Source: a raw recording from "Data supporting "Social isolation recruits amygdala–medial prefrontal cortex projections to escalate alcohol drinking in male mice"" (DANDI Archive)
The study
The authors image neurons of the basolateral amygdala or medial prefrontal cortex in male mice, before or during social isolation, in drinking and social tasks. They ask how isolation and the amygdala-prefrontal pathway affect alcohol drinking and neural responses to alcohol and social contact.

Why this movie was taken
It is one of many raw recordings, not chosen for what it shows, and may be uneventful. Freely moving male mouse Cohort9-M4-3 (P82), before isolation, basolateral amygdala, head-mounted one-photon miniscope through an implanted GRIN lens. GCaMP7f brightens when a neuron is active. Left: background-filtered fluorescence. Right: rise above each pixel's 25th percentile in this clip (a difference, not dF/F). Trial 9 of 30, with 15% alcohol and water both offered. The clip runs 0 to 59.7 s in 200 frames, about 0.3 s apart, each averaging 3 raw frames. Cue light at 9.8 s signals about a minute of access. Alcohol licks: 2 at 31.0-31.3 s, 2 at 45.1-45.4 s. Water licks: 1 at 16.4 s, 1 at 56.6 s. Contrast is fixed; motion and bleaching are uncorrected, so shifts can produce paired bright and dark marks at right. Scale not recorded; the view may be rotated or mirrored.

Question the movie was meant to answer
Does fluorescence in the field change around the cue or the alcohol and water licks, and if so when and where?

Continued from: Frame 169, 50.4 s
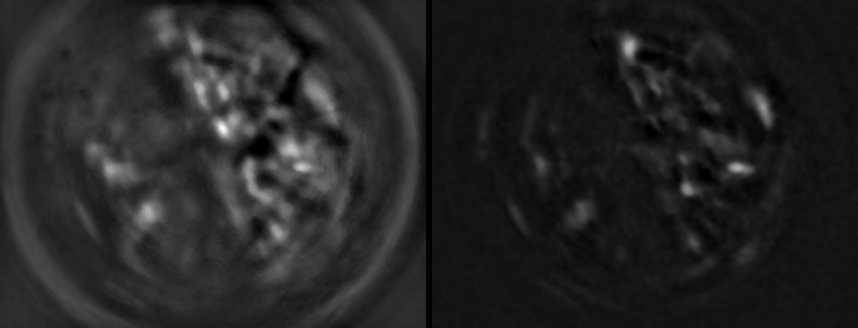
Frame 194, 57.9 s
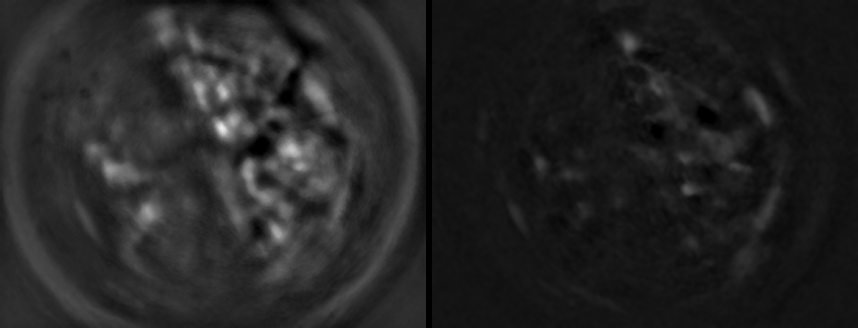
The active amygdala neurons wind down together toward the second water lick at 56.6 s, and no strong response to it appears. The narrow, elongated neuron or process loses calcium steadily and is faint by 57.9 s, also losing prominence in the filtered image. The compact neuron, the arc and the neuron at the end of the inner edge fade too. Their declines last several seconds, as after most peaks in this trial, so slow calcium clearance may contribute as much as tapering firing. They start well before the lick, so water did not cause them.

A few weak, blurred patches on the rimward side step up at about 56.1-56.7 s, among them the deeper patch near the vessel, and some stay raised at 57.9 s. The earliest begins before the lick, so these could accompany approach or a small focus change rather than water itself. The neuron that jumped at the first water lick does not respond this time.

Two compact dark spots deepen by 55.5 s, one at the elongated neuron, the other at the neuron beside the vessel-like band that was repeatedly active. Both cells may now be at their quietest in the trial, although bleaching, focus or displacement could also lower them. By 57.9 s, no population-wide rise appears.

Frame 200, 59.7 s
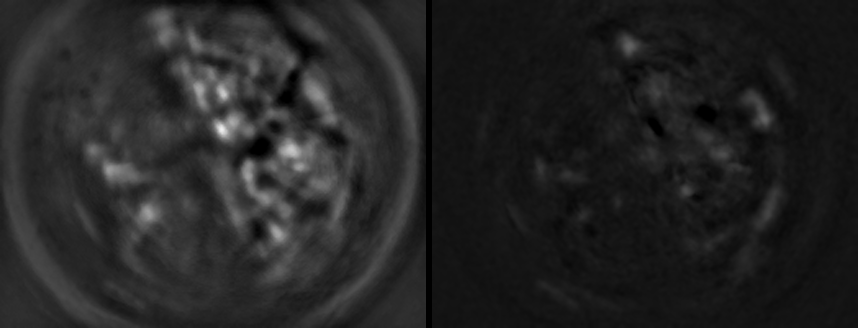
The amygdala population ends the trial quiet, with no broad rise by 3.1 s after the second water lick. Signals near the vessel-like band and over several resting bright cells strengthen together at 58.2-58.8 s, then weaken by 59.1 s. Dark edges come and go with them, so tissue movement explains most of this rather than a delayed water response. The weak deeper patch that stepped up around the lick stays slightly raised. The compact neuron keeps a low signal and dims again by 59.7 s, consistent with further calcium clearance, although another shift occurs then.

The arc across the vessel-like band continues its slow decline but gains a brighter, hooked end by 58.8 s and keeps it through the calmer 59.1-59.4 s. A second cell there may be modestly active, but a lasting change in tissue position remains possible. The dark spot at the elongated neuron widens, shrinks and narrows with the shifts, so how far its resting signal has really fallen is uncertain.

Across the trial, small sets of neurons took turns being active, several of them more than once, often before cue or licks; weak or single-cell responses remain possible.

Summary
Basolateral amygdala neurons admit calcium when they spike, and GCaMP7f reports this as brightening. Small sets of neurons took turns being active within a largely quiet population, and several came on more than once. An elongated neuron on the inner edge, possibly two touching cells, held high calcium from 0 s past the 9.8 s cue, then declined gradually to a low level by about 23 s. A deeper neuron rose from about 12.9 s and peaked at 15.9-16.2 s. A far-end neuron peaked near 23.4-24.0 s. A compact neuron, active weakly from about 20 s, dominated from 39.6 s. A narrow cell or process, active near 21 s, rose again from 44.7 s and peaked near 48 s. Rises often lasted 1-3 s, which suggests repeated spiking. Most signals took about 3-8 s to halve, as in another mouse of this study, although jGCaMP7f can halve in about 0.3 s elsewhere [PMC10060165]. Continued firing and slow clearance of calcium cannot be separated here. Tissue displacement recurred, most strongly around 0-2 s, 5.4 s, 10.5 s and 32.7-34.8 s.

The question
The movie answers partly. Fluorescence in individual cells clearly changes, but no response across many cells to cue, alcohol or water is visible; the background filtering would hide a diffuse one. After the cue, two neurons on the inner side of the crowded region rise from about 11 s, 1-1.3 s after the light, during displacement but outlasting it. At the 16.4 s water lick, one cell beside the vessel-like band jumps between 16.2 and 16.8 s, the best-timed lick-related change, but it does not repeat at 56.6 s. Before the first alcohol licks two cells rise (29.1-30.6 s), so contact did not start them; a faint patch at 31.2 s and a cell at the end of the inner edge at 32.1 s follow contact. At the second bout, the narrow cell and that same end cell rise at 44.4-44.7 s, before the 45.1 s lick. A few weak patches step up around the 56.6 s water lick, beginning just before it. One trial cannot separate event-locking from coincidence, since cells switched on throughout.

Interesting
1. The elongated neuron stayed raised for about 20 s without any recorded cue or lick to start it. It may code a lasting state; in rats, some amygdala neurons keep firing for minutes after an event [PMC9638002]. I am fairly confident of the early activity, but not of its low level at the end, where a dark spot marks the cell, because displacement or bleaching could contribute. Motion-corrected traces across all 30 trials, or electrophysiology, would test this.

2. Different cells dominated in succession at about 0, 15, 24, 40 and 47 s, but not as a simple one-pass sequence: the compact cell rose at about 20 and 38 s, the narrow one at 18 and 44.7 s, and one beside the vessel-like band near 4, 20, 30 and 38 s. I am confident of the turnover and of these repeats, but not of any order. Comparing cell order across trials with time-shuffled traces, alongside video, would test this.

3. Cells rose shortly before both alcohol bouts, and one end-of-edge cell rose about 1 s after the first lick and 0.5 s before the second. This may reflect approach or anticipation rather than alcohol contact. I have low confidence, because there are only two bouts. Aligning activity to approach, aborted approach and licking at each spout would test it, and blocking the spout could separate approach from contact.

